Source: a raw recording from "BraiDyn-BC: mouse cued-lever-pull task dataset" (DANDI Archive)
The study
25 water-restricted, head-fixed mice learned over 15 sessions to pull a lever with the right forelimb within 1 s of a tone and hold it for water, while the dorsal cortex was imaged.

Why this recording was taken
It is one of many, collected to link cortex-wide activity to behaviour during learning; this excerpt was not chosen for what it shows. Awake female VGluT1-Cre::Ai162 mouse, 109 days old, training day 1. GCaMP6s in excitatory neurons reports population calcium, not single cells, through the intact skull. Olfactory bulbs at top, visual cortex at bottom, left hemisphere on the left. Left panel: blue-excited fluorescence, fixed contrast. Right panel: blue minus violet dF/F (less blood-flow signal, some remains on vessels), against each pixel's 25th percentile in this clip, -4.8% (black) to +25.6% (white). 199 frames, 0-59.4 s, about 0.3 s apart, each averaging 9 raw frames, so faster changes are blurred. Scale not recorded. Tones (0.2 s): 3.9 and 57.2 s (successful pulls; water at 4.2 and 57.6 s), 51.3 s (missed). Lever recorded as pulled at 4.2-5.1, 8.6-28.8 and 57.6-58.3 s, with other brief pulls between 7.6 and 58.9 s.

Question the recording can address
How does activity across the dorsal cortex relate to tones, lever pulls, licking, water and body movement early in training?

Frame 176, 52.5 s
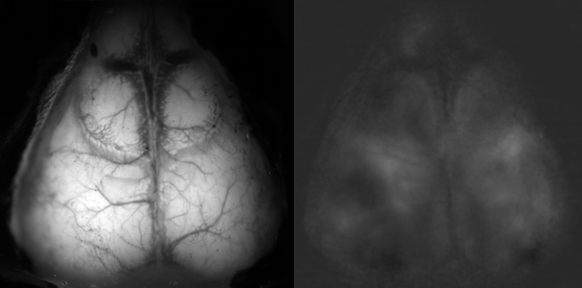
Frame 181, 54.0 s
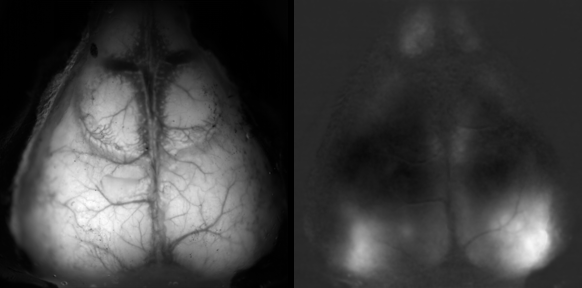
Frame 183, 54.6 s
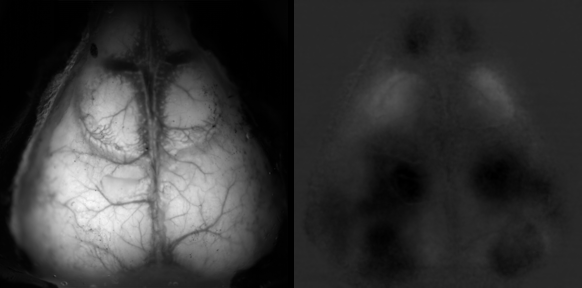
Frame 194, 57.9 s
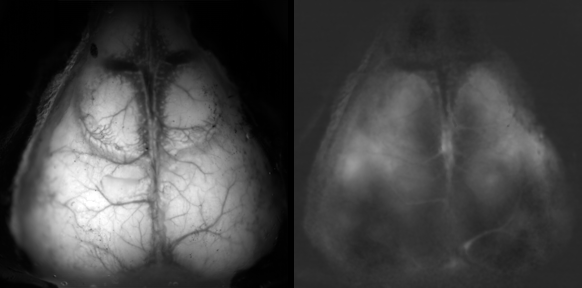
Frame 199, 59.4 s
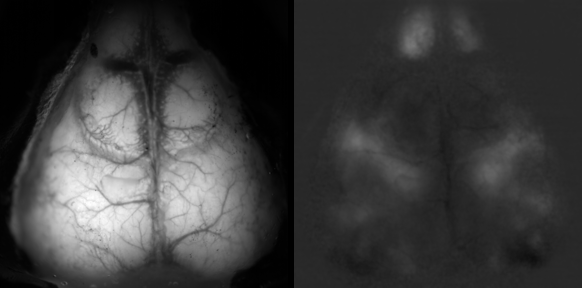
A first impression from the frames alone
Lateral frontal cortex stays active while somatosensory and visual cortex fall below reference in a still mouse. Frames show an opposed map at 49.2 and 50.7 s and again at 54.3-55.8 s: both lateral frontal strips are active while limb somatosensory and visual cortex sit below reference. The notes record no lick contact or pull during these episodes and body movement at about 0.4-0.8 of the session mean. The pattern preceded one missed and one successful tone. Before the first tone (3.3 s) lateral frontal cortex was not active, so the state is not obligatory before a tone. Possible causes (inference): waiting or withholding, jaw movement that misses the lick sensor, drowsiness, or loss of movement-linked drive to sensory cortex. Both late tones followed several seconds without pulls; if the task requires lever quiet before a tone, stillness before tones is imposed by design and need not reflect expectation.

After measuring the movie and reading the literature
Frontal cortex active during two lever pauses
In two pauses without lever pulls late in this one-minute clip, a frontal patch on both sides of the mouse's brain was more active while limb and visual areas were quiet; one other mouse clearly did the same and a second may have, but the same mouse did not on two later days, and the cause is untested.

The first reader's pattern is there, in both of the episodes named. At 48.3-51.3 and 54.3-57.2 s a compact patch of anterolateral frontal cortex lies about 3.5% above reference on both sides, while limb cortex lies 2-4% and visual cortex 1-3.5% below. The frontal signal is present in the blue images alone, absent from the implied violet signal, and not due to motion. The posterior half is weaker than it looks. Reference here means the quietest quarter of a clip rich in movement, and in blue light alone limb cortex is only 0.3-1.6% below it. The episodes are separated by a lick, a movement bout and a visual burst.

What is missing comes first. No face video, pupil or silencing could be examined, and the task itself ties tones to lever quiet, so waiting, expectation, preparation and small jaw movements cannot be told apart. The opposition between frontal and posterior cortex is no stronger than chance alignment of slow signals (p=0.19), so I do not claim that one suppresses the other.

The posterior fall is ordinary: limb cortex follows body movement in six of six clips. The frontal activity is not a map of stillness. It is absent before the first tone of this clip, and frontal cortex instead follows movement in the same mouse on days 10 and 15 and in mouse 122. In this clip and in mice 78 and 54 it correlates with time since the last pull or lick (r 0.65, 0.64, 0.24). A stricter gap-by-gap test is secure only in mouse 78, borderline in mouse 54 and in this clip, and not shown in the other three. My earlier pooled result, a rise in 31 of 38 gaps, depends on where the early window is placed and reverses to 14 of 38 if it starts at the end of the last action; I set it aside. Mouse 78 repeats the opposed map, in brief runs.

Preparation for the next lick or pull is the likeliest account (about 50%, inference). Covert orofacial movement is close behind (about 30%), favoured by a lateral patch in episode 2. An unrelated frontal fluctuation remains possible (about 15%).

In the passages I read, the source paper does not report it. The nearest known result is PMC8285666: in trials without jaw movement, delay activity narrows to ALM. What is left is the setting, an uncued, task-imposed pause in the first days of training, in a few one-minute clips. PMC9671502 reports the opposite sign before self-paced pulls. I score the finding low: real pixels, ordinary components, cause undetermined.

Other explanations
A. Covert orofacial movement that the lick sensor and load cell miss: about 30%. For: a lateral, orofacial-looking patch joins in episode 2 (+2.5/+1.8%) and in many mouse-78 frames. Against: it is only +0.8/+0.7% in episode 1. Untested without the face video, which exists in the dandiset.
B. No linked state: posterior decay plus an unrelated frontal fluctuation, shown as opposed by the per-pixel 25th-percentile reference: about 15%. For: opposition p=0.19 in the main clip and 0.6-1.0 in the others; the main-clip gap test is not significant. Against: the frontal signal tracks elapsed quiet time in three clips.
C. Drowsiness: about 3%. Against: lick at 51.9 s and prompt pull at 57.6 s. Pupil not available.
D. Blood flow, motion, focus or bleaching as source of the frontal rise: under 2%. Blood-flow correction does deepen the limb deficit.
E. Frontal suppression of sensory cortex: not tested and under 5%. Limb cortex falls in 31 of 38 gaps, including clips without a frontal rise.

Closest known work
Nearest: PMC8285666 (Esmaeili 2021; opened). Wide-field imaging; in trials without jaw movement, delay activity becomes localised to ALM while firing elsewhere returns to baseline. Same: focal frontal activity without measured movement, other areas at baseline. Differs: whisker-triggered 1 s delay, expert mice, lick task; here an uncued interval of several seconds on days 1-3 of lever training, without jaw video.
PMC12851927 (opened at passages): frontal spiking ramps over seconds before timed licks. Differs: electrophysiology, cue-started.
PMC8186564 (Orsolic 2021; opened at passages): wide-field, stationary mice recruit secondary and primary motor cortex without movement, modulated by temporal expectation. Differs: driven by visual evidence.
PMC9671502 (Mitelut 2022; opened at passages): self-initiated lever pulls; motor cortex inhibited from about 5 s before. Similar task, opposite sign.
PMC10120783 (opened at passages): the most anterior M2 nodes increase at spontaneous stopping of locomotion.
Left as new: only the setting (uncued task-imposed pause, first days of training), in a few one-minute clips.

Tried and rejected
- Opposition beyond chance: circular shifts give p=0.19 in the main clip and 0.62-1.0 in the others. Rejected as a claim.
- Still minus moving map: frontal is higher when still in 3 of 6 clips, lower in 3 of 6. Not a general stillness map.
- Pooled gap test (late minus 1-2 s after last event): 31 of 38 gaps rise, p=0.00014. I do not rely on it: gaps within a mouse are dependent; without mice 78 and 54 it is 17 of 24, p=0.06; and with the early window moved to the event end it reverses to 14 of 38 (4 of 24 without those two mice), because frontal is active during pulls and undershoots afterwards. Per clip, shift p is 0.09 (main), 0.30, 0.37, 0.36, <0.006 (mouse 78), 0.06 (mouse 54). Only mouse 78 keeps the rise firmly under every window; mouse 54 keeps 4 of 7 gaps with the event-end window.
- Blue only, same test: main 2 of 4 gaps, p=0.23; mouse 78 6 of 7, p<0.006; mouse 54 6 of 7, p=0.09.
- Pre-tone versus other quiet frames: main 2.6 vs 1.3%, mouse 54 5.7 vs 4.0%, mouse 78 has only 3 comparison frames. Expectation and elapsed quiet time cannot be separated.
- Pull-onset averages: no consistent frontal ramp except in mouse 78 and perhaps mouse 54.
- Limits: regions placed by hand, in other mice partly guided by the still maps, no atlas; violet reconstructed from 8-bit panels; the first main-clip quiet gap, 28.8-32.8 s, contains body movement.
- Projection, averaging, excerpting: averaging 9 raw frames only blurs in time and cannot create a lateralised frontal rise. The per-pixel percentile reference sets the sign of 'below', and display clipping truncates depth. The one-minute excerpt limits the main clip to four quiet gaps and could have favoured or missed the state.

